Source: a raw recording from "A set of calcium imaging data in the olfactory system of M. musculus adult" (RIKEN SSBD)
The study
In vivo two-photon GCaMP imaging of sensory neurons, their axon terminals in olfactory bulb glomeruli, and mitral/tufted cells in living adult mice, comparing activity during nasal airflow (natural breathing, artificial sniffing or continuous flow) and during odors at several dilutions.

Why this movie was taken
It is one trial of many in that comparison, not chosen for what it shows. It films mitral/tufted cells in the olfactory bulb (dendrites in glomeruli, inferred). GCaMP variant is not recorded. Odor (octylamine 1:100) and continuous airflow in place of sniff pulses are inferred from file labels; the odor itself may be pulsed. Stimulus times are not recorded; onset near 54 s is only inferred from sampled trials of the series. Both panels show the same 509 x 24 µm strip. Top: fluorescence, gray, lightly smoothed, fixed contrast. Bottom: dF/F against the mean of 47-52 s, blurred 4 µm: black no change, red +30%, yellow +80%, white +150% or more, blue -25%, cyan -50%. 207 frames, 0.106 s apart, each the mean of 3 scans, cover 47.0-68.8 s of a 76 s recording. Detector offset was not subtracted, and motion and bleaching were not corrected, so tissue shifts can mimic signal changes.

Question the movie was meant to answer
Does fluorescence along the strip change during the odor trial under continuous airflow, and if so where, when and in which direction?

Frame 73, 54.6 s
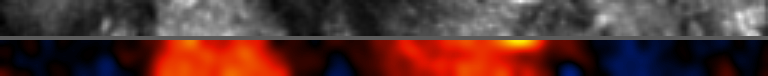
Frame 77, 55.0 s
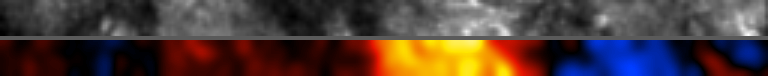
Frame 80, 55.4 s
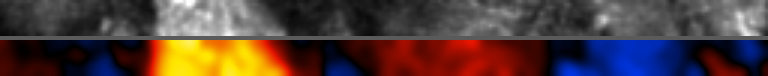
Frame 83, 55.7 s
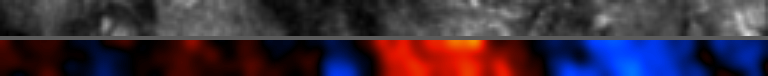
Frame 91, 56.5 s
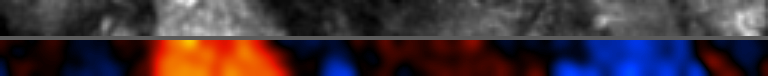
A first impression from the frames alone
A glomerular territory is suppressed by odor under continuous airflow, although it rises with the same odor under periodic airflow. Seen here: the patch falls on average nearly 20% below baseline from about 55 to 60.5 s, dips about 25% with each drive, and its core recovers by 61.2 s. The earlier comparison with other trials found the decrease again in a continuous-airflow repeat, but a rise in two periodic-airflow trials, where the patch also swings 15-20% with each sniff before odor. Inference: continuous flow keeps these tufts tonically active, so odor can only remove activity, whereas sniff pulses leave room for excitation. The sign of an odor response would then depend on mechanical state rather than on odor identity alone. Routes include lateral inhibition, octylamine blocking this glomerulus's receptor, or the odor valve briefly reducing the airflow that drives it.

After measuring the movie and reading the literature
Same odor dims or brightens one glomerulus territory
In one mouse, a patch of olfactory-bulb tissue dims when octylamine is pulsed into a steady airstream (2 of 2 trials) but brightens when the same odor comes with rhythmic artificial sniffs (2 of 2 trials); whether odor or a change of airflow causes this is untested.

What is missing comes first. There were no blank valve pulses, no-flow trials, sensory-terminal recordings or interleaved trials, so the cause is untested. The count is one patch in four trials of what appears to be one mouse.

Within that limit the observation is firm. Under steady airflow with pulsed octylamine, the patch falls about 19% on the movie's scale and is back at baseline by 61-62 s, in 2 of 2 trials. With rhythmic sniffs it rises 12-17%, in 2 of 2. Each change is 5.6 to 12.4 baseline standard deviations. Averaging three scans into one frame, choosing the 47-68.8 s excerpt, and an unsubtracted offset can rescale these changes, but could not produce opposite signs: the sign survives added offsets and subtraction of scattered light. In-plane motion is tiny; axial motion is unmeasured.

The fall is paced by odor pulses: 1.67 Hz, with a clear dip at 15 of 20 pulses, against 0-11% of baseline positions. Its low follows the excited x = 160-270 territory by 0.12-0.19 s. This looks like inhibition, but the direct prediction failed. Bigger pulses in measured neighbours did not give deeper dips, and a small fall may begin before they are active, convincing in one trial and within noise in the other.

The patch follows sniffs before odor and rests 22-38% higher under steady flow, depending on black level. This fits tonic airflow-driven activity from which odor takes some away. But some patches that do not follow sniffs are also brighter. The stronger claim, that odor can only remove activity, is contradicted: with sniffs plus odor the patch exceeds its steady-flow baseline.

The chief rival is the valve lowering the airflow. The right-end sniff-driven territory argues against a simple loss, since it falls about 37% of the way to its sniff trough while the patch falls about 78%, and it barely pulses. It does fall, however, and territories may differ. Extra flow could likewise add to the rise under sniffs, because all three sniff-driven territories gain.

The sign change is local: strong in one of three sniff-driven territories, weak in one, absent in one.

The nearest paper opened, PMC6597857, already reports odor-locked suppression visible only when ongoing activity is high. PMC8059884 ties such suppression to reduced input. What remains is the reversal in one territory between steady and rhythmic airflow, which I did not find in print. The probable source paper could not be read and may show it in Figure 8 or S8.

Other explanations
1. The odor valve lowers the steady airflow (about 27%). For: no blanks; the possible early dip before any excited neighbour; the right-end territory falls too; no relation between dip size and neighbour pulse size. Against: the patch drops about 78% of the way from baseline (0.403) to its sniff trough (about 0.205), while the right-end territory drops only about 37% of that way (0.464 to 0.404, trough about 0.30), and pulses 2-3% against 26% with sniffs. Territories may differ in steady-flow sensitivity. Not excluded.
2. Odor delivery adds flow in periodic mode, so the rise is mechanical (about 25% for a share of the rise; compatible with any account of the fall). For: all 3 sniff-driven territories gain. Against: no decisive test; the dim gap, which follows sniffs by about 20%, does not rise with odor.
3. Octylamine blocks this glomerulus's own receptor (about 15%). For: quick, reversible, pulse-locked; PMC8059884 found MT suppression nearly always matched by less glutamate input. Against: the same odor raises the patch with sniffs, unless rival 2 explains that rise.
4. Trial order or state drift rather than airflow mode sets the sign (about 6%). For: blocks are not seen interleaved. Against: two like trials per block agree closely.
5. Motion, bleaching, vessels, or display (about 2%). Against: checks. Axial motion was not measured.

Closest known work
Nearest: PMC6597857 (opened, passages). Artificial inhalation with GCaMP6f; some mitral and tufted cells are suppressed after each odor inhalation, the fall being 'only apparent when ongoing activity ... is sufficiently high'. Same: phasic suppression that needs a high baseline. Left as new: the reversal of sign in one territory between steady and rhythmic airflow.
PMC8059884 (opened, passages): suppressive MT calcium signals nearly always go with reduced glutamate signal. Differs: no airflow-mode comparison.
PMC3027679 (opened, passages): rat; nasal flow rate changes spontaneous and odor-evoked MT patterns, and it cites earlier work that steady flow gives continuous mitral firing. Differs: compares pulsed flow rates in single units.
PMC13116878 (opened, passages): basal glomerular activity depends on airflow. Differs: basal levels.
PMC11908152 (opened, passages): MT glomeruli include suppressed types and types that change sign with concentration. Differs: the variable is concentration.
PMC7335155 (opened, passages): antagonism in sensory neurons. Differs: odor mixtures.
PMC6030445 (opened, passages): active sniffing changes MT response size.

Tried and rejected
Uniform brightness or bleaching: territories change in different directions. In-plane motion: at most about 0.25 px. Different tissue: rejected by structural correlation. Saturation: 0.05%. Black level and scattered light as the source of either sign: rejected. Ceiling as the reason for the decrease: rejected. Airflow mode as a general rule for sign: rejected, x = 160-270 rises in 4 of 4 trials. Dose relation between measured neighbour pulses and dips: looked for, not found. The falls of the dim spot at x = 325-350 (4 of 4 trials) are within its noise, z -0.6 to -1.9. The bright spot (x = 596-608) and edge (x = 672-682) beside the patch share its signs, but are adjacent and not counted as independent. A first registration script failed on a library argument and was rerun.

